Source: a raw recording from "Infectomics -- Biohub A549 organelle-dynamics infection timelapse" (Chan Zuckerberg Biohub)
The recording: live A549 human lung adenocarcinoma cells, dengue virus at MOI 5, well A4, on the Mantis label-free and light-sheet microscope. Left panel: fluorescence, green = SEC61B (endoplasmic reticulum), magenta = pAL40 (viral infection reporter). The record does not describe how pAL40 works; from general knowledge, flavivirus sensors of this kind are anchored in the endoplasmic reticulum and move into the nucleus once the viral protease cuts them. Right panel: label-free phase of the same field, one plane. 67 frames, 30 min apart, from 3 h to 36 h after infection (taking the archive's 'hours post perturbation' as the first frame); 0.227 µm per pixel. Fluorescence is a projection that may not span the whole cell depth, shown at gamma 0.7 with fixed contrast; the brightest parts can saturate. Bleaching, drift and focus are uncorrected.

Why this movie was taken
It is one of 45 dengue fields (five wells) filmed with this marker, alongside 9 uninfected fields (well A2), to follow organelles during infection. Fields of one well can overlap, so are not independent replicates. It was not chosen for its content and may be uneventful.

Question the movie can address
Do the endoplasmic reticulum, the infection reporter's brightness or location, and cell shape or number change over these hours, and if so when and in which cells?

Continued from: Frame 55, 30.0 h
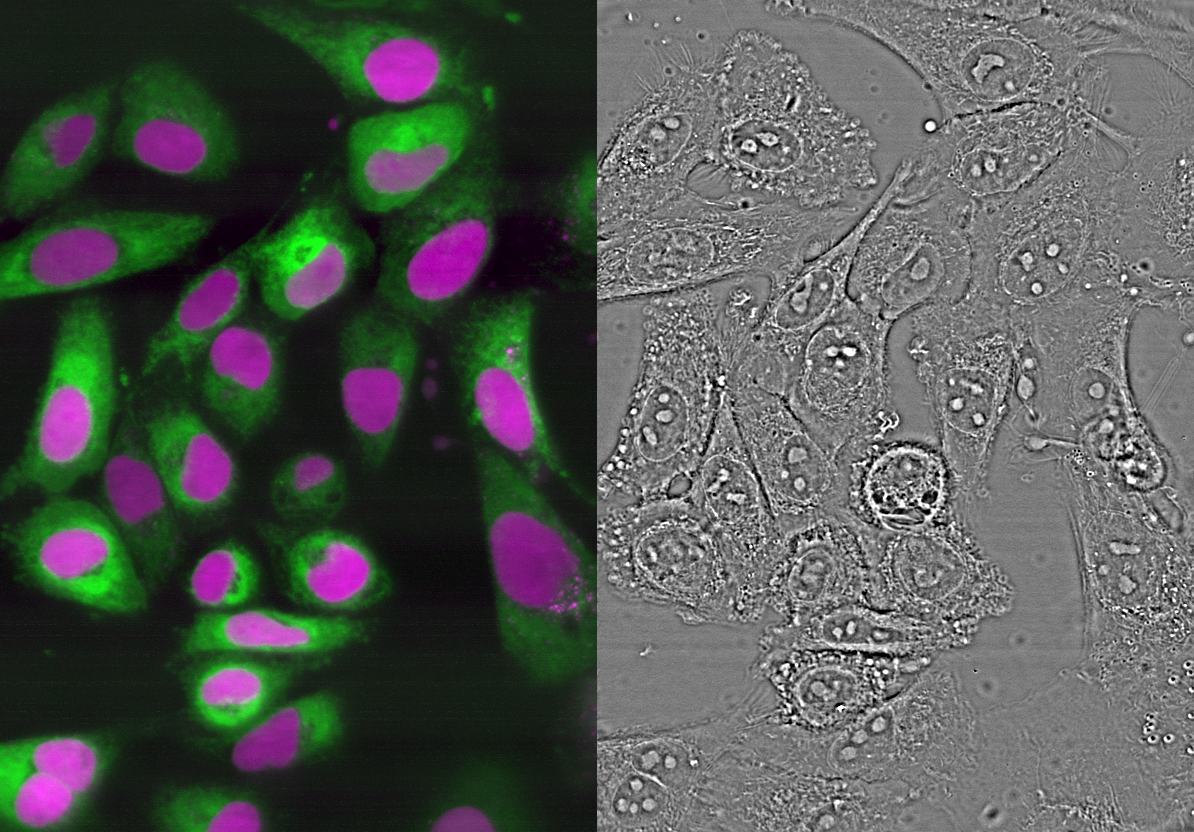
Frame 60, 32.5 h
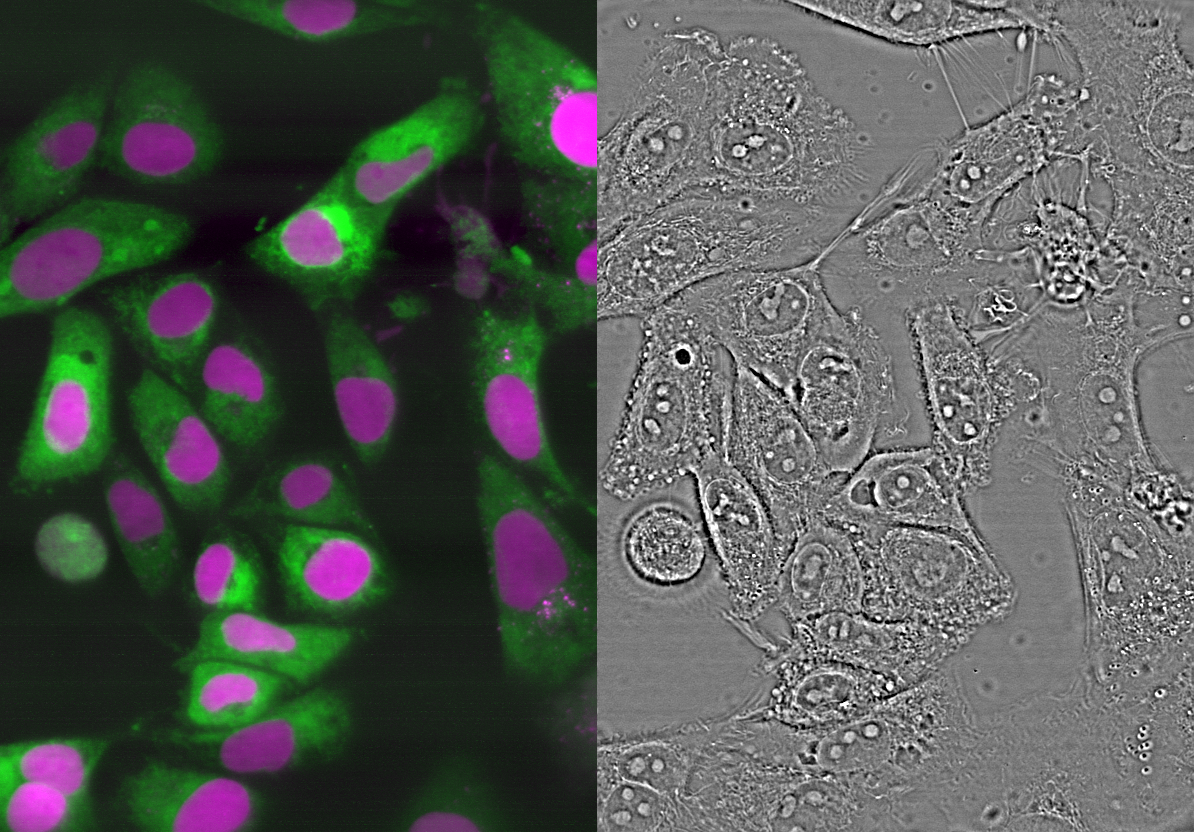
A second reporter-positive cell probably dies, while the vacuolated cell partly recovers. The dying cell, below the upper SEC61B-rich daughter, is spread with a bright oval nucleus at 30 h. By 30.5 h it has collapsed onto retraction fibres, with SEC61B and pAL40 dim and partly intermixed. Its nuclear remnant fades further, and by 32.5 h the body is vesiculated. Rapid contraction followed by slow signal loss suggests apoptosis with later membrane failure, though viral cause is unproven.

The vacuolated cell respreads from 31 h, SEC61B refills its cytoplasm, and its nuclear area rises from about 47 to 80 µm², so even heavy vacuolation need not lead straight to death. Recovery is incomplete: large voids remain at its edge at 32.5 h. A neighbour forms a ring of marginal voids at 31–32 h that has largely cleared by 32.5 h. A single void appears in a SEC61B-rich cell.

Another SEC61B-rich cell releases pAL40 throughout its cytoplasm at 31.5 h, when phase shows clumped bars that are probably condensing chromosomes, and it rounds by 32 h. Mitosis is the likeliest reading, although it still shows no daughters at 32.5 h. The upper daughter's ER ring closes into a dense cap, disfavouring a lasting vacuole.

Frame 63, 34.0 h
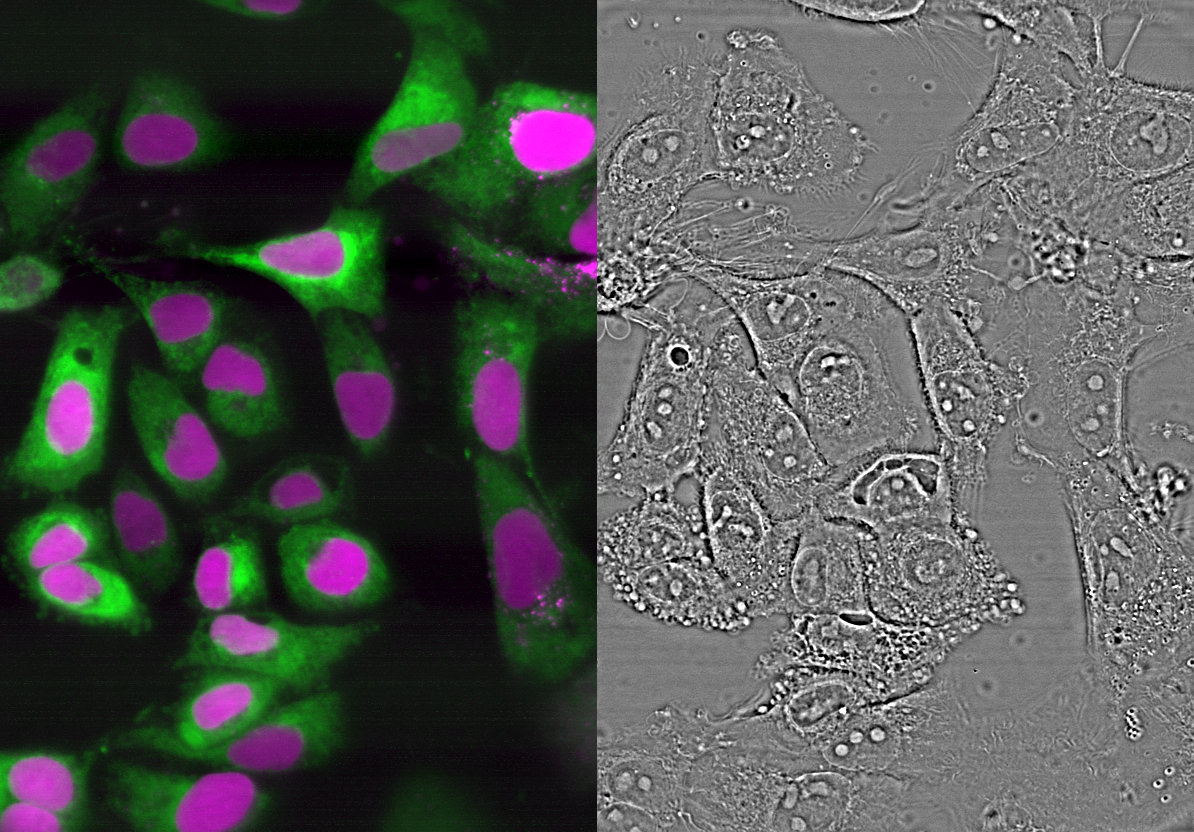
Dengue-exposed cells again split between division and collapse, while vacuolation returns and spreads. The rounded SEC61B-rich cell was in mitosis: by 33 h it is two irregular, blebbing bodies with pAL40 dispersed, and by 33.5 h two daughters are respreading with nuclei refilled with reporter, so division still completes at this late stage of infection.

The large flat cell at the left edge probably dies. Its nuclear pAL40 dims and turns patchy as it pulls back onto retraction fibres at 33 h. By 33.5 h it is a small body of vesicles with SEC61B around a weakly positive nuclear remnant, and no daughters follow. Loss of nuclear-envelope integrity is likely; viral cause remains unproven.

The vacuolated cell that had respread relapses: its edge voids widen into crescents around a still-positive nucleus from 33 h, so its recovery was brief. In the lower cluster, a reporter-positive cell fills with many small voids by 33.5 h, with SEC61B reduced to a mesh between them. The capped upper daughter stretches a tapered, ER-containing process toward the vacated space, and her cap flattens along an elongating nucleus, again tying its shape to cell tension.

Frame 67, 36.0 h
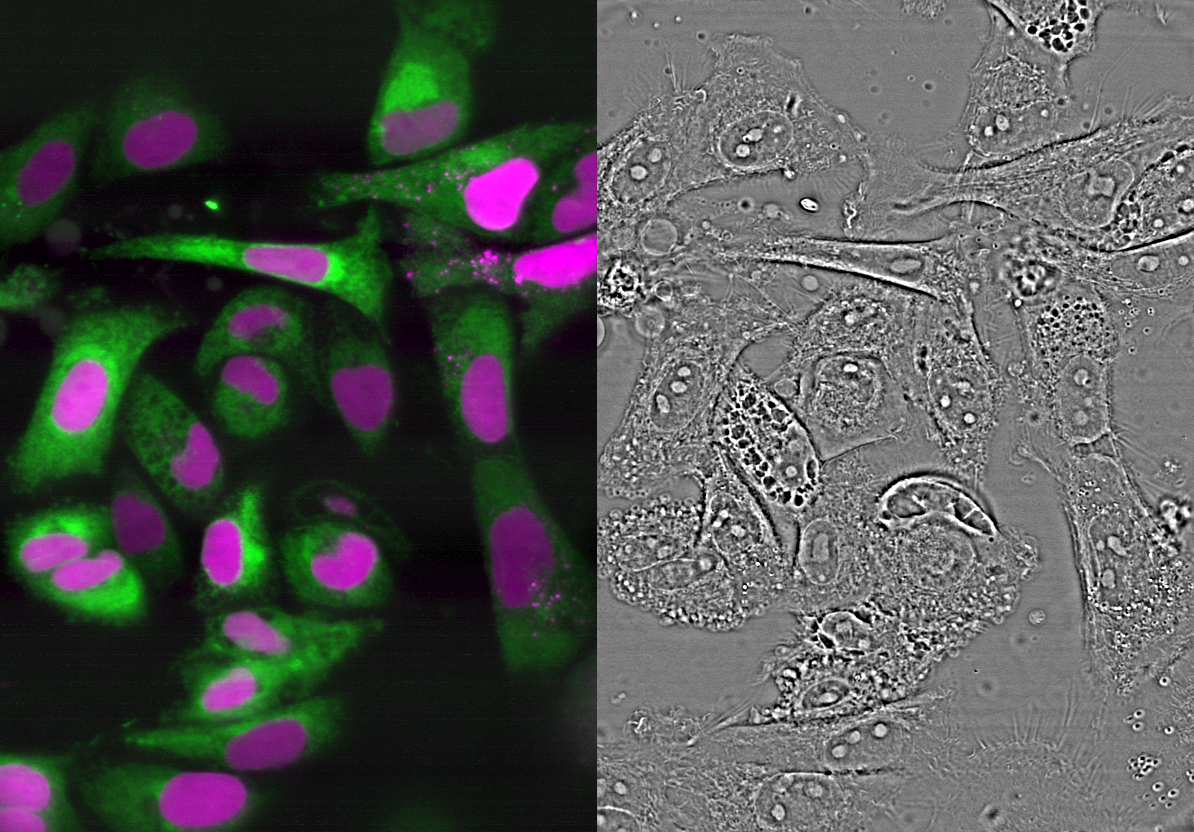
Cytoplasmic vacuolation now spreads to several reporter-positive cells, making it the clearest late change in this field. The elongated cell with the notched nucleus shows a few voids at 35 h and is packed with them by 36 h, its SEC61B reduced to a mesh between them. Cells at the upper edge and in the right-hand column also vacuolate, and the lower cluster stays vacuolated. The first cell to vacuolate now fails: between 34 and 36 h its crescent voids enlarge, its nuclear area falls to about a quarter, and total nuclear pAL40 drops by roughly 85%. Death is probably under way, although cell folding could hide part of the nucleus.

In other work, Zika virus causes ER-derived vacuoles and paraptosis-like death [PMC6971992]. Here, clear SEC61B rims would support an ER origin, but I cannot distinguish them from ER squeezed around swollen endosomes. A single void in a SEC61B-rich cell shrinks and disappears after 34 h, so not every void is lethal. Uninfected cells examined at the same times are not packed with voids, whereas cells in two other infected wells are, so infection is the likely cause.

The capped daughter stretches into a spindle and her nucleus narrows, while the brightest pAL40 cell extends a process, so motility persists. I see no division.

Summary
In these A549 cells SEC61B marks the ER, where dengue translates and cleaves its polyprotein; if pAL40 is an ER-anchored protease sensor, cleavage should send it to the nucleus. At 3 h pAL40 follows the ER network and nuclear rim, with bright cytoplasmic puncta and dim nuclei. From about 9 h it moves into nuclei while leaving the cytoplasm, in most cells by 13.5 h; slower SEC61B-rich sisters follow by 15 h. One SEC61B-positive cell stays dark because it carries almost no reporter. Cells keep migrating and dividing, including reporter-positive ones (19–23 h, and 33–33.5 h). In mitosis pAL40 disperses, then refills daughter nuclei, often within 30 min. From about 12 h SEC61B concentrates in juxtanuclear patches, most densely in one lineage. Probable deaths begin at 26.5, 30.5 and 33 h. Vacuolation appears in one cell at 25.5 h, eases around 31–32.5 h, then returns as that cell's nucleus shrinks, and affects several cells by 36 h.

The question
Largely yes. The reporter changes location: nuclear pAL40 rises from about 9 h, is strong in most cells by 13.5 h and persists to 36 h, with individual cells differing by several hours. Three uninfected fields from one well keep dark nuclei and ER-bound pAL40 to 36 h, even after division, while infected fields in two other wells shift on the same schedule. A similar sensor in U2OS cells begins to move at about 8 h and reaches half-maximum near 14 h [PMC9640912]. The shift therefore depends on infection; cleavage by the dengue protease is inferred. The ER also changes: local SEC61B peaks rise from about 1.6 to 2.2 times the surrounding cytoplasm by 16–20 h, with smaller or similar rises in the two other infected wells and none in uninfected fields, though cell compaction may contribute. Vacuole-packed cells appear in all three infected fields examined and in none of the uninfected ones. Early blebbing is shared with uninfected cells. Cell number in view rises between 3 and 20.5 h (about 15 to 25), then stays near 26, but migration prevents a growth or survival rate.

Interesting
1. Vacuolation can ease, but recovery may not last. The first vacuolated cell respread by 32.5 h without clearing all its voids, then lost most nuclear pAL40 as its nucleus shrank by 36 h; a neighbour cleared a ring of voids within about 1.5 h. This could be ER or endosomal swelling. I am confident of the sequence and the infected–uninfected difference, unsure of the compartment. Test with ER-lumen and endolysosomal markers, electron microscopy and longer filming.

2. Reporter-positive cells divide, and daughters reload pAL40 quickly, whereas uninfected daughters stay dark. The signal therefore probably reflects accumulated, already freed reporter rather than current protease activity, and infection by this measure does not block mitosis. Division is clear; the reporter interpretation is moderate to strong. Test by adding an NS2B-NS3 inhibitor after nuclear gain, using a cleavage-resistant sensor, and staining divided cells for viral protein or RNA.

3. ER gathers beside nuclei across infected fields from about 12–20 h, with dense caps in one cell and both its daughters from 23 h. Uninfected cells can also indent their nuclei against juxtanuclear ER, so infection may strengthen a normal arrangement. Viral membrane expansion, cell compaction and high SEC61B expression remain possible. The trend is clear in these fields, the cause is not. Test with centrosome and double-stranded RNA labels, nocodazole, and uninfected cells matched for shape and SEC61B level.

